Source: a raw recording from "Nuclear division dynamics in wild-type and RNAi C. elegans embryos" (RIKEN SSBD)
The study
A collection of 3D time-lapse DIC recordings of early C. elegans embryos, either wild type (N2) or with one gene silenced by RNAi, made to measure nuclear division dynamics.

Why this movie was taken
It is one recording of many, not chosen for what it shows, and it may be uneventful. It shows one embryo after RNAi of rps-3 (labelled Y71H2); wild-type recordings with the same layout are in the collection. Imaging is label-free DIC, so there is no fluorescent marker and grey levels do not report any molecule. The six panels are six focal planes of the same embryo, 3.5 µm apart, in reading order; a nucleus can pass from one panel to the next. There are 180 frames, 40 s apart, from 0 to 119.3 min; 0.158 µm per pixel. Time zero is the start of recording; time since fertilisation is not recorded. Anterior is not marked. Frames were shrunk and divided by their median brightness, so overall brightness changes over time cannot be read. Eighteen frames are missing and appear black. Material between or outside the six planes is not seen in focus.

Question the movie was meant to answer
When and where do nuclei divide in an early embryo after this gene is silenced, and does this differ from wild type?

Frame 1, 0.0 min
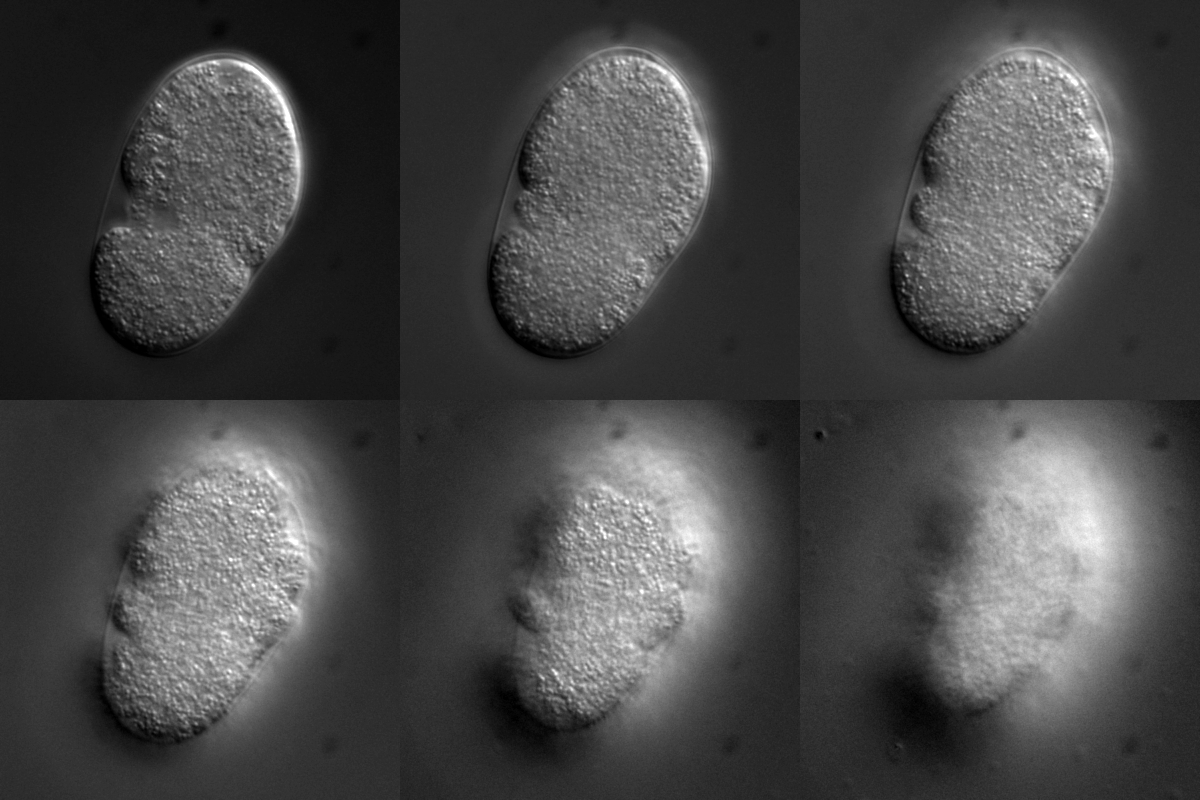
This is a one-cell *C. elegans* embryo inside its eggshell, its cytoplasm packed with yolk granules and lipid droplets that give DIC its coarse texture. Pronuclei and spindles exclude these granules, so they should appear as smooth areas. Normally the sperm centrosome triggers polarity: actomyosin contraction flows toward the future anterior, PAR proteins separate, the pronuclei meet, and an off-centre spindle produces a larger AB and a smaller P1 cell, which then divide asynchronously.

The experiment asks whether losing RPS-3, a small-ribosomal-subunit protein, alters these divisions. Ribosomes loaded by the mother could carry the embryo through early cycles, so a defect might reflect poor protein synthesis during oogenesis as much as in the embryo.

The cortex is contracting now. Deep indentations cut into both flanks, most strongly on one side in the first plane, and smaller pits mark the cortex around the constriction. This fits ruffling and pseudocleavage during polarization. It does not yet show which end is posterior, because neither tip is clearly ruffled. Cytokinesis is less likely, because granular cytoplasm continues across the constriction and no spindle or paired nuclei are visible. I cannot identify a pronucleus with confidence in any plane; one may lie outside the focal planes or be hidden among granules. One frame cannot establish an RNAi effect.

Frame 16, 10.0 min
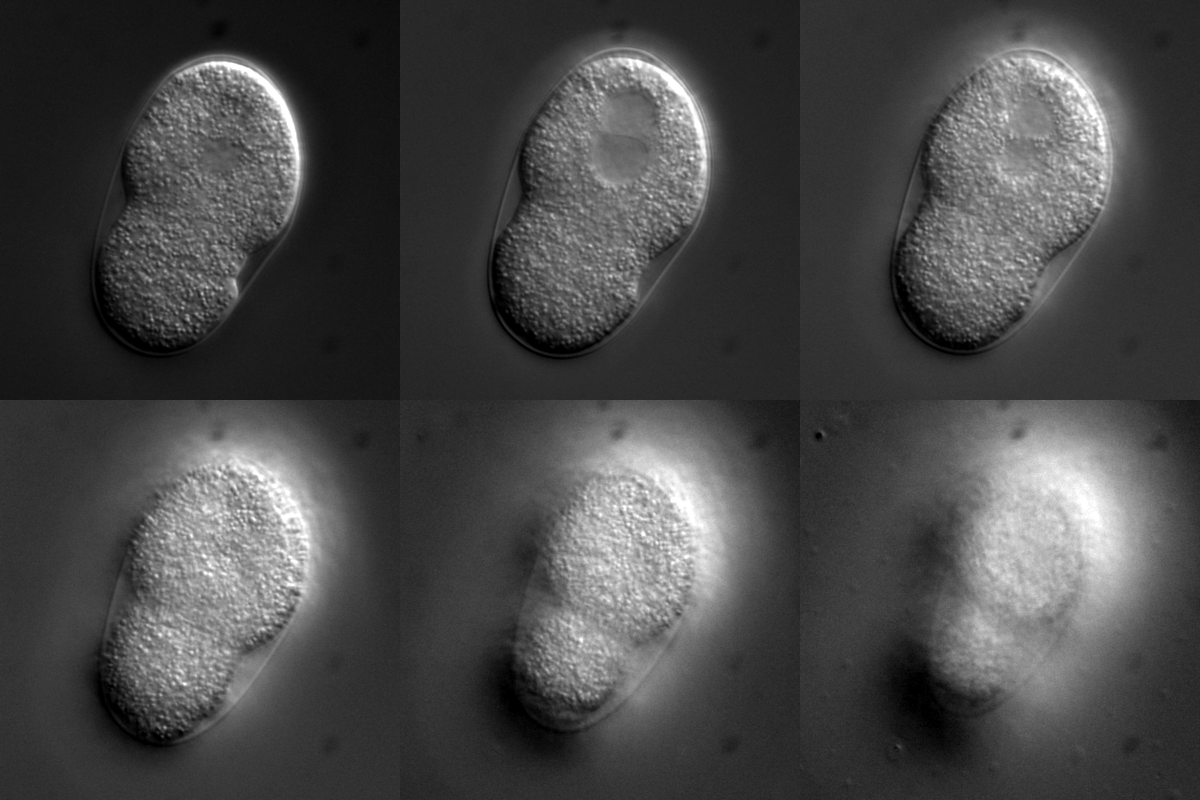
The two pronuclei have formed, enlarged and met, so the embryo is still in its first cell cycle and approaching mitosis. From 0.7 min one smooth pronucleus sits against the tip of the broad end and another lies beside the constriction. The second travels into the broad half while the first barely leaves its tip. They touch by 6.0–7.3 min and are larger and pressed together by 10.0 min, growing probably through nuclear import. In wild type, dynein and sperm-centrosome microtubules draw them together.

The furrow deepens until about 9 min, then becomes shallower without separating the cytoplasm in the upper planes, which identifies it as pseudocleavage. This relaxation probably reflects falling actomyosin contractility.

The meeting place suggests that the broad end is posterior. In wild type the female pronucleus starts anteriorly, the male one posteriorly, and they meet in the posterior half (PMC5838244), so the traveller here is probably maternal. The first spindle's position and division asymmetry should help decide; an RNAi effect cannot yet be inferred.

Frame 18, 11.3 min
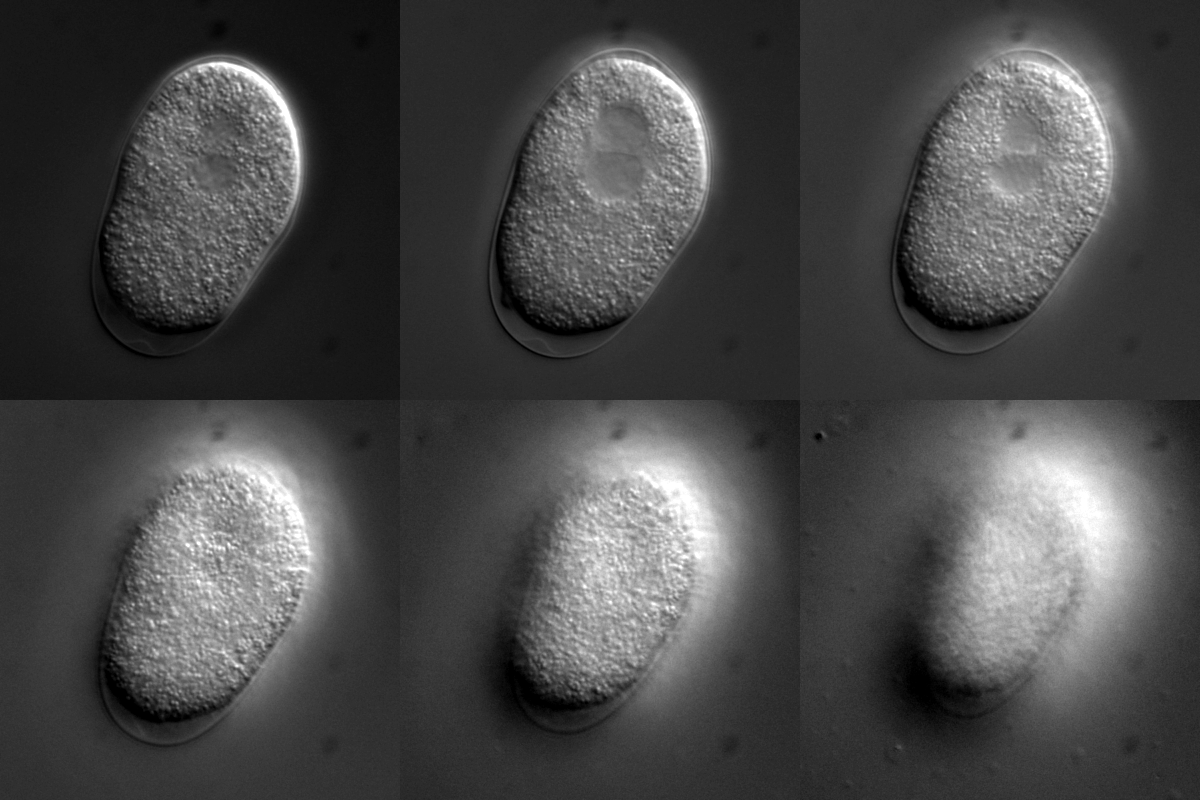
The cortex has released its pseudocleavage constriction, and the zygote is a single smooth oval again. The furrow is still clear at 10.0 min, shallow by 10.7 min and gone by 11.3 min, even in the deeper planes where it was sharpest. Such fast, complete reversal without a dividing membrane fits falling actomyosin contractility before mitosis. As the waist fills out, the narrow end withdraws from the eggshell; at roughly constant cell volume, perivitelline fluid probably moves from the flank gaps into the space left there.

The pronuclei remain intact, pressed together along a flat face and stacked along the long axis. Both have shifted slightly, by a few micrometres, toward the cell middle, mostly after 10.7 min. This may be the start of centration, which in wild type relies on microtubules and dynein, though cytoplasm flowing as the cell rounds could contribute. Movement away from the broad end favours that end being posterior. Neither nuclear envelope breakdown nor a spindle is visible yet.

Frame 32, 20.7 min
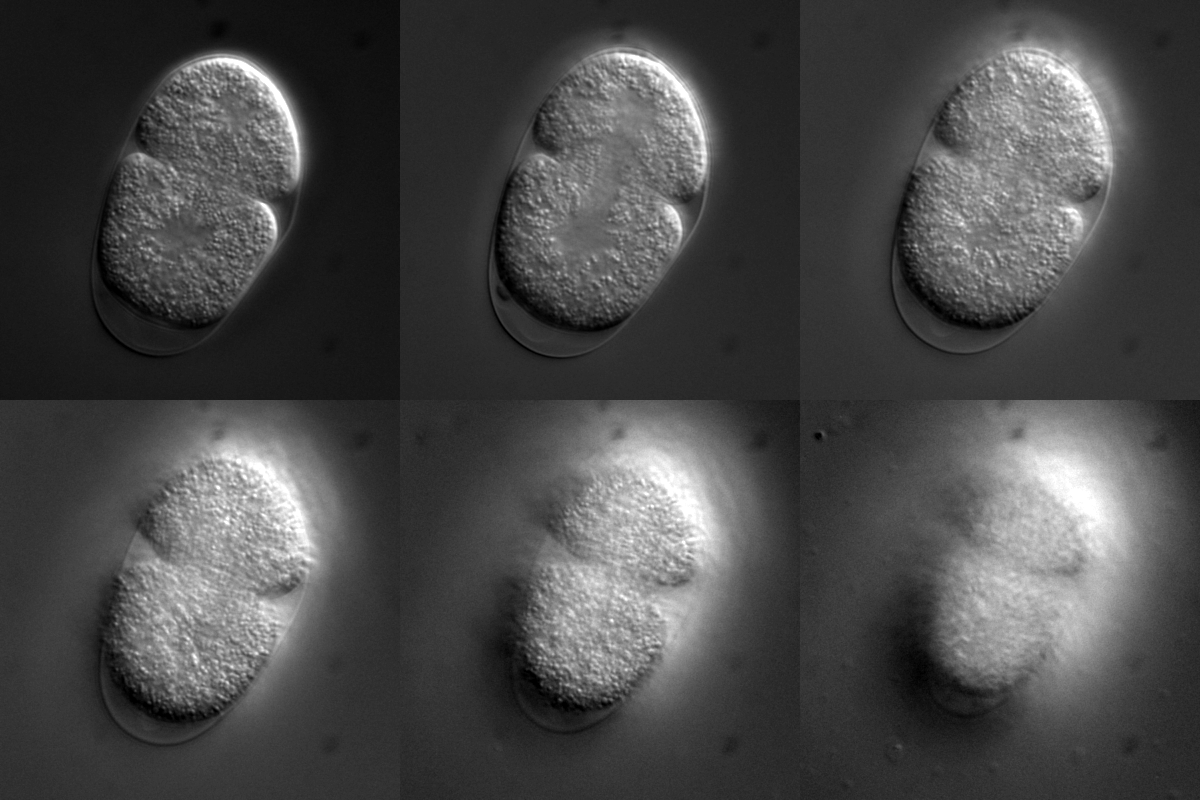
The zygote has gone through its first mitosis and is now in cytokinesis. The joined pronuclei move to the cell centre by 12.7 min. On the way they turn: stacked along the long axis at 11.3 min, they lie obliquely at 12.7 min and nearly side by side across it by 14.0–14.7 min. In wild type this rotation brings the centrosomes onto the long axis. Their sharp outlines are lost by 16.0 min, so nuclear envelopes probably broke down at about 15–16 min. The clear area then lengthens along the long axis, as expected once the centrosomes are aligned, and by 19.3 min furrows indent both flanks. By 20.7 min they cut deeply, while a clear zone still runs between them and widens in each half. Granules radiate around the clear area in the narrow-end half, as expected where aster microtubules organise cytoplasm around a spindle pole. An actomyosin ring probably drives the ingression.

The furrow lies closer to the broad end, leaving the smaller cell there. This supports the broad end as posterior (future P1) and suggests that polarity and off-centre spindle placement still work. No rps-3 defect is evident so far.

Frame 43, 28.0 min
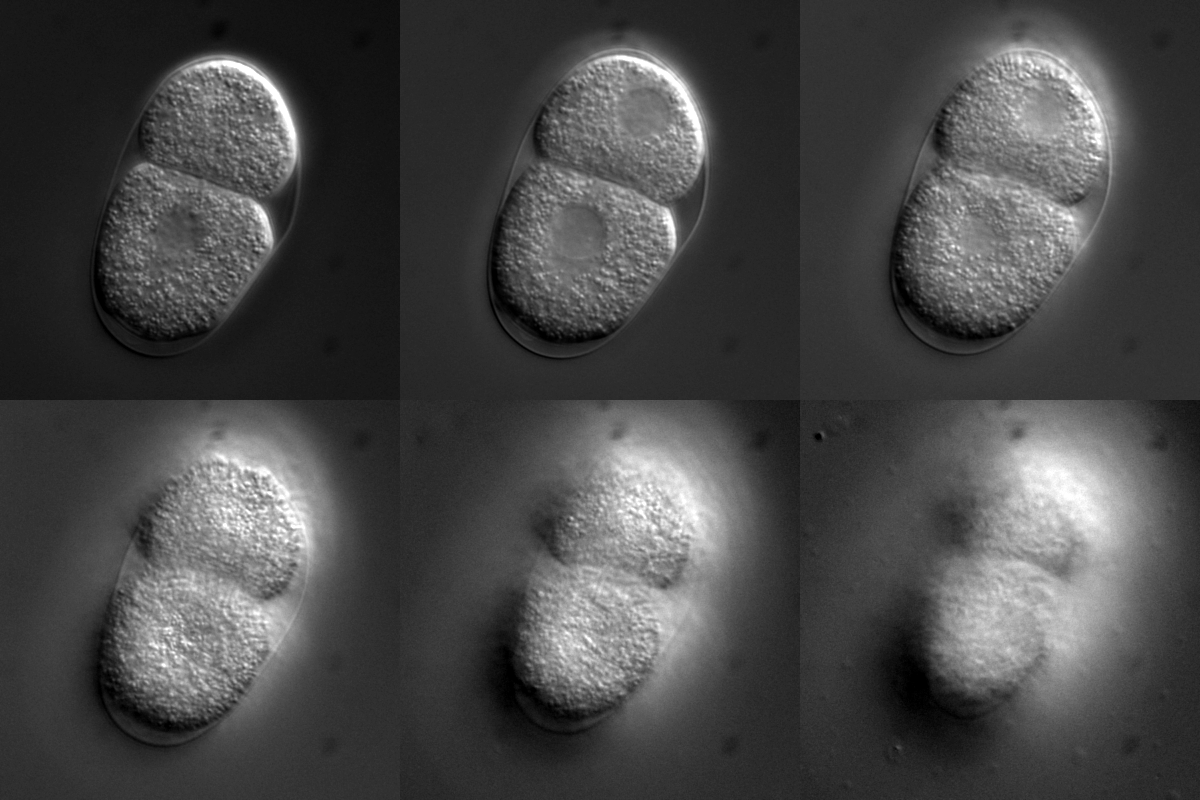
The embryo has completed its first division and both daughters are in interphase. A continuous boundary separates them by 23.3 min and is clear through the deeper planes, so unlike the pseudocleavage furrow this ingression ended in two cells. The larger narrow-end cell is probably AB and the smaller one P1.

Nuclei are reforming in both cells. Only vague clear patches are visible at 23.3 min, but AB has a sharp, round nucleus by 25.3 min, and both nuclei enlarge through 28.0 min. This probably reflects chromosomes decondensing and new envelopes importing proteins. AB's nucleus is larger and has shifted from the new boundary toward its cell's middle, while P1's lies off-centre, toward the posterior and one flank. Microtubules probably position both.

The boundary, nearly flat at first, now bows into P1, and AB spreads into the gap at its end of the eggshell, suggesting that cortical tension relaxed after cytokinesis. Growth of both nuclei shows that nuclear rebuilding works despite rps-3 RNAi; any slowing of the cycle remains untested.

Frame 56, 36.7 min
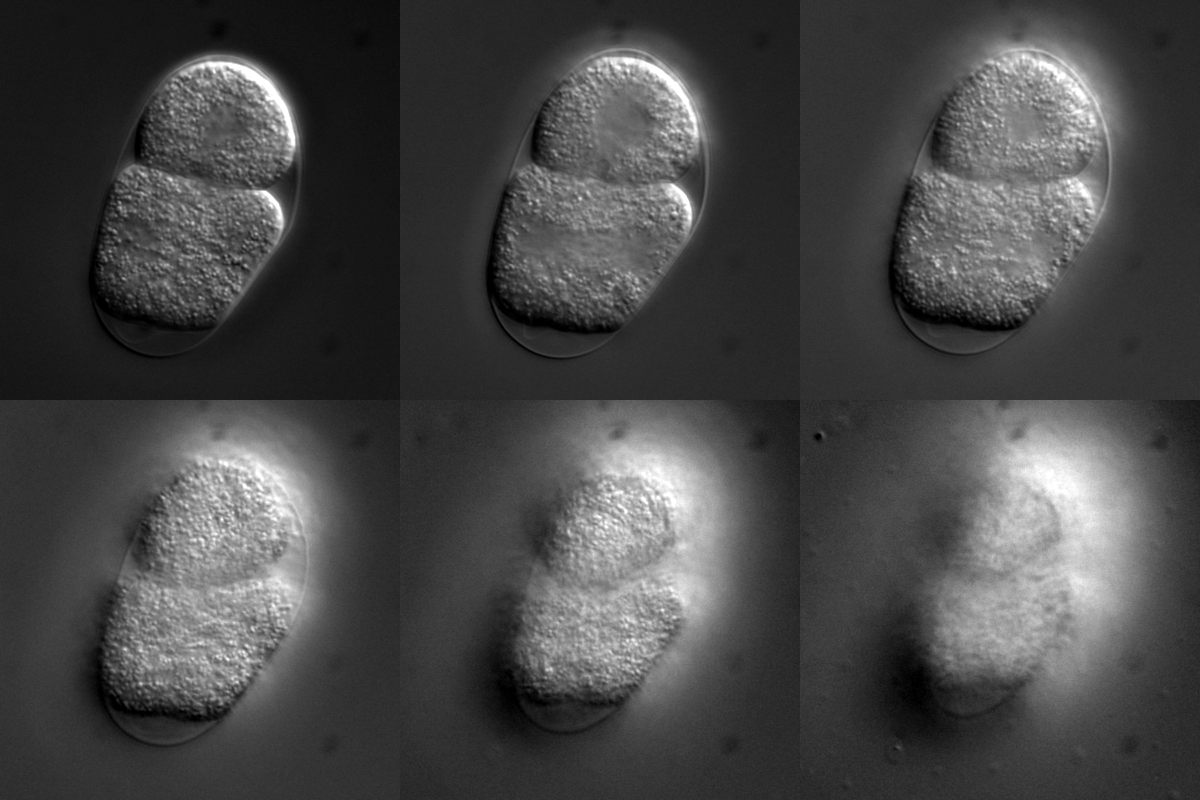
AB has entered mitosis ahead of P1 and is now in anaphase. Its nucleus is still distinct at 32.0 min, less sharply bounded at 34.0 min and only a vague clear area by 35.3 min, so its envelope probably broke down around then. By 36.7 min a clear, granule-poor band crosses AB at right angles to the embryo's long axis, as expected of an elongating spindle and its asters.

AB bulges into P1 until 35.3 min, probably through mitotic rounding. It then quickly widens into the flank gap, flattens against P1 and leaves the anterior eggshell. The slight dip at its anterior edge may be an early furrow.

P1's nucleus moves nearer its cell's middle, and its outline blurs at 36.7 min, suggesting that breakdown is starting. AB's lead matches wild type, where PAR polarity and checkpoint differences delay P1. About 17 min separates the first and AB anaphases, showing no obvious arrest; subtle slowing needs temperature-matched controls.

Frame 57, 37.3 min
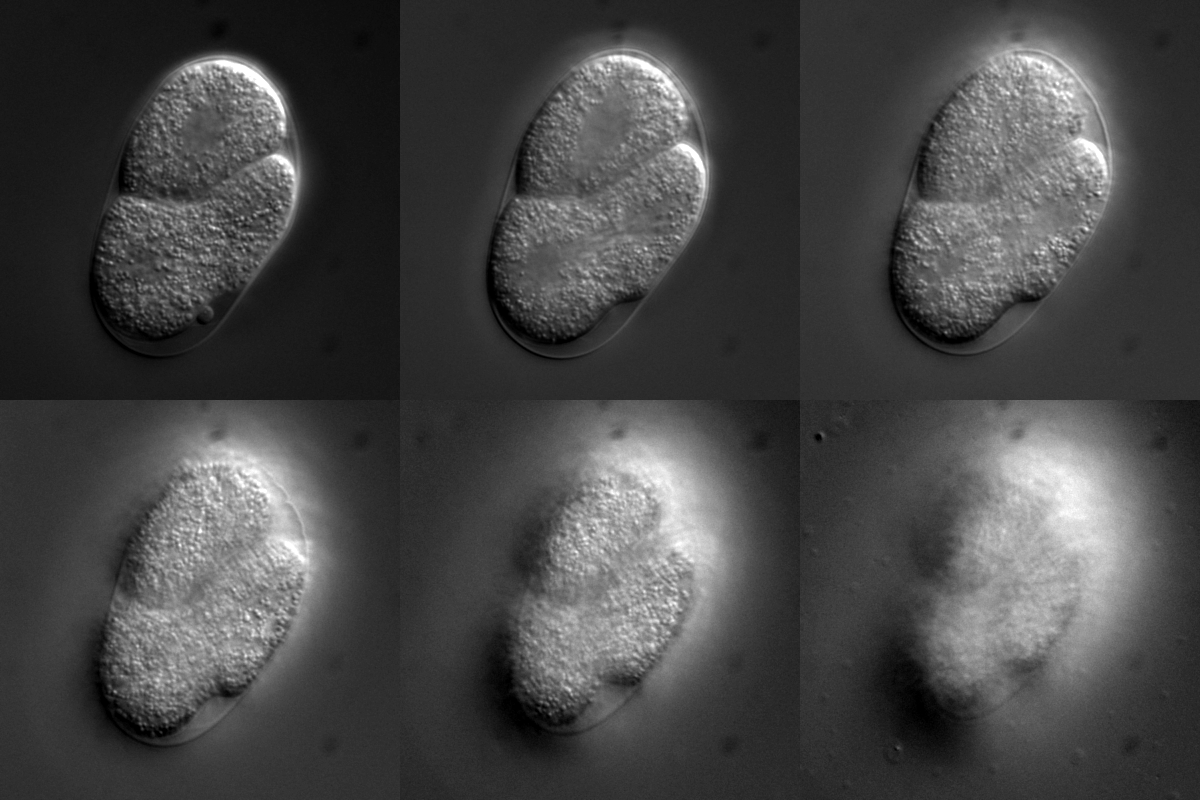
AB is in late anaphase and starting cytokinesis, and its elongating spindle is skewing within the confined eggshell. In only 40 s its clear band changes from transverse to oblique: one granule-poor pole region moves toward the anterior end, the other posteriorly along the opposite flank, with fine streaks between them that are probably spindle midzone fibres. AB refills much of the anterior gap, and its boundary with P1 tilts as P1 extends forward along the other flank. Probably the lengthening cell cannot fit across the shell, so it slides toward the long axis. In wild type this skew sets up the anterior ABa and posterior ABp.

The earlier dip is now a clear notch through several planes, supporting an early furrow, visible only on AB's free side so far. A small round body beside it is probably a polar body, which would support this end as anterior.

P1's clear area is now oval and lacks a sharp outline, so its envelope has probably broken down, shortly after AB's. Skewing appears normal, with no clear rps-3 defect.

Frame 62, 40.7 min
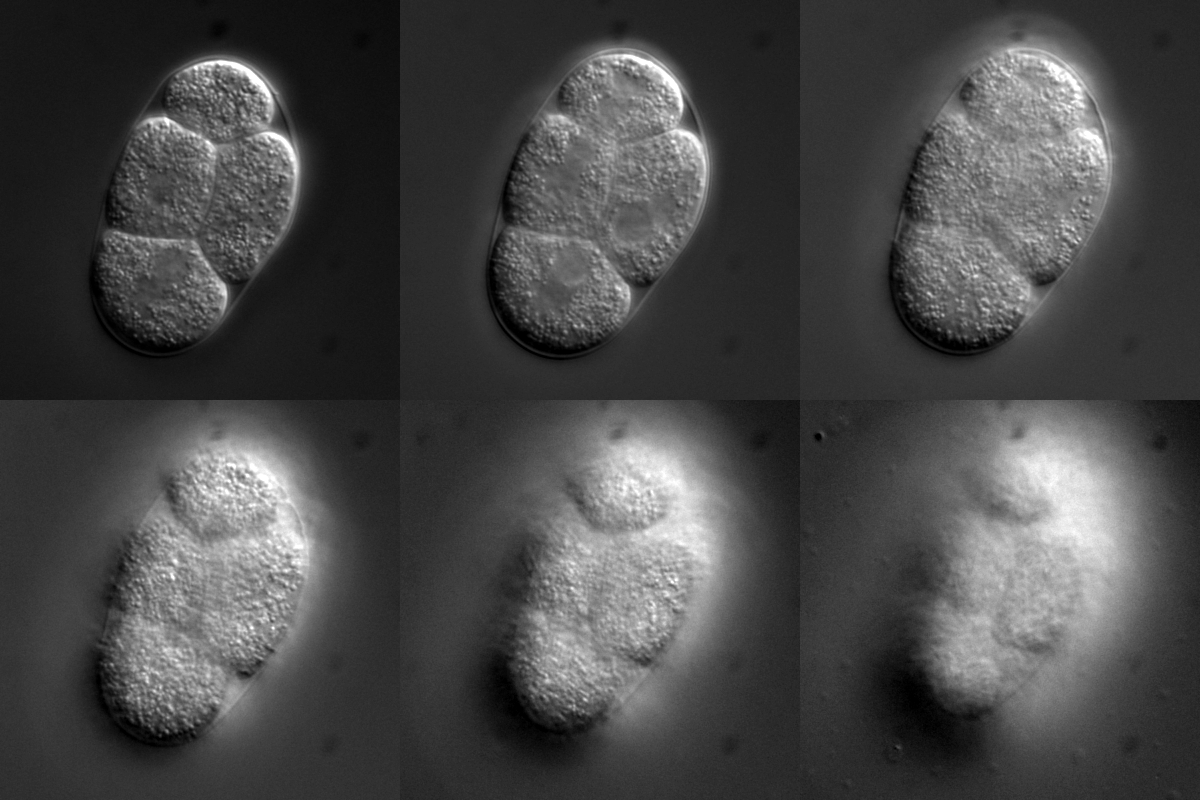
The embryo has gone from two cells to four by completing two divisions, AB first and P1 about 2 min later. AB's one-sided furrow sweeps inward; by 38.0 min a boundary already crosses AB in the deeper planes, and the upper planes follow by 38.7 min. Meanwhile P1's clear area lengthens along the embryo's long axis, unlike AB's initially transverse spindle. P1 is undivided at 39.3 min but split by 40.7 min, so its furrow closes quickly.

P1's posterior daughter, P2, looks smaller than its sister EMS, suggesting that P1 kept its polarity. ABa fills the anterior end, while ABp and EMS lie side by side. This is the wild-type diamond, produced by AB's skew within the shell. ABp touches P2, a contact that in wild type allows Notch signalling.

ABa and ABp have rebuilt round nuclei; EMS and P2 show only vague clear areas, consistent with their later mitotic exit. Division order and geometry therefore show no obvious rps-3 defect.

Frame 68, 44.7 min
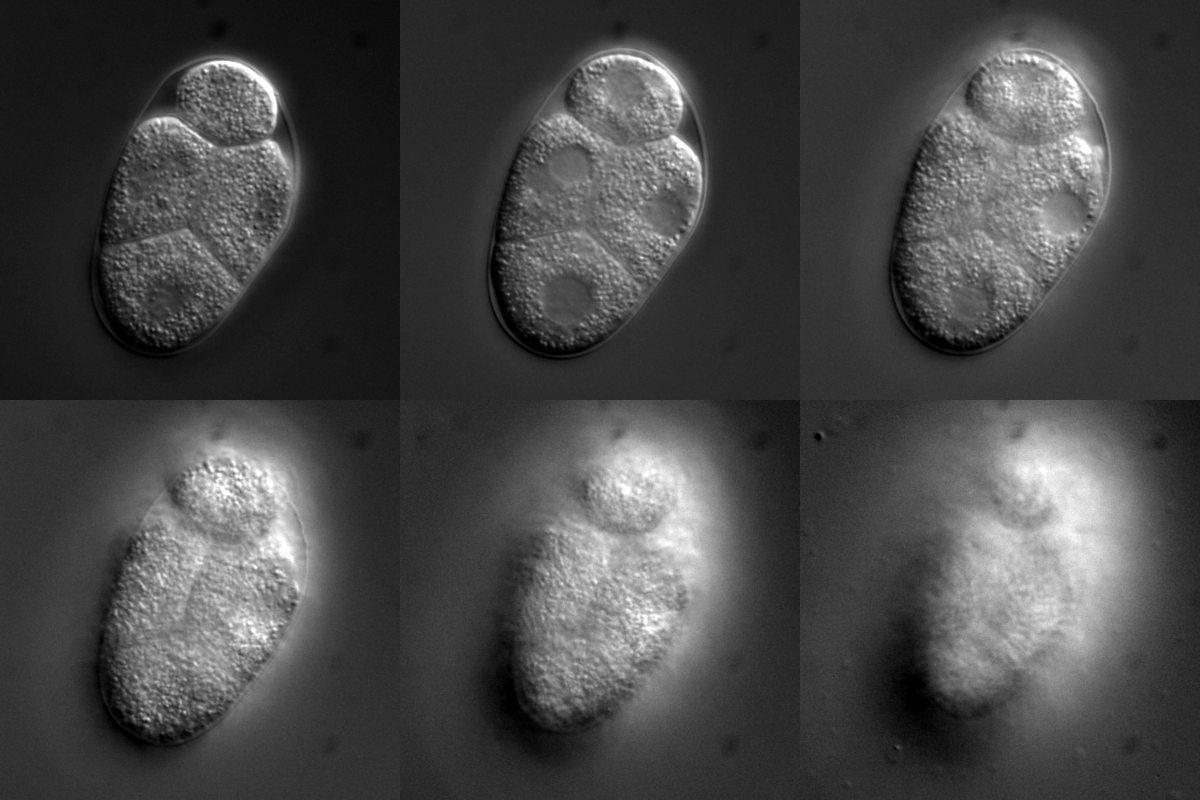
The embryo is in four-cell interphase: its nuclei are rebuilding and its cells are pressing more closely together. ABa's nucleus grows markedly and moves away from the inner boundaries toward the middle of its cell. It is large and round by 42.7 min, and spans the first three planes by 44.7 min. ABp's nucleus stays distinct while shifting toward the outer flank and into a deeper plane. EMS's vague clear area becomes a sharp nucleus at about 42.7 min, but P2's remains poorly bounded, perhaps because it is small, out of focus or rebuilding later. Nuclear import probably drives this growth, and microtubules the movements.

The cleft between ABa and ABp closes, and the boundaries of ABa with EMS and ABp straighten into an angle. Cortical tension has probably relaxed after cytokinesis, letting adhesion and shell confinement flatten these contacts. P2 instead stays rounded and draws back from the posterior shell, suggesting a stiffer cortex or pushing by its neighbours. No rps-3 defect is evident.

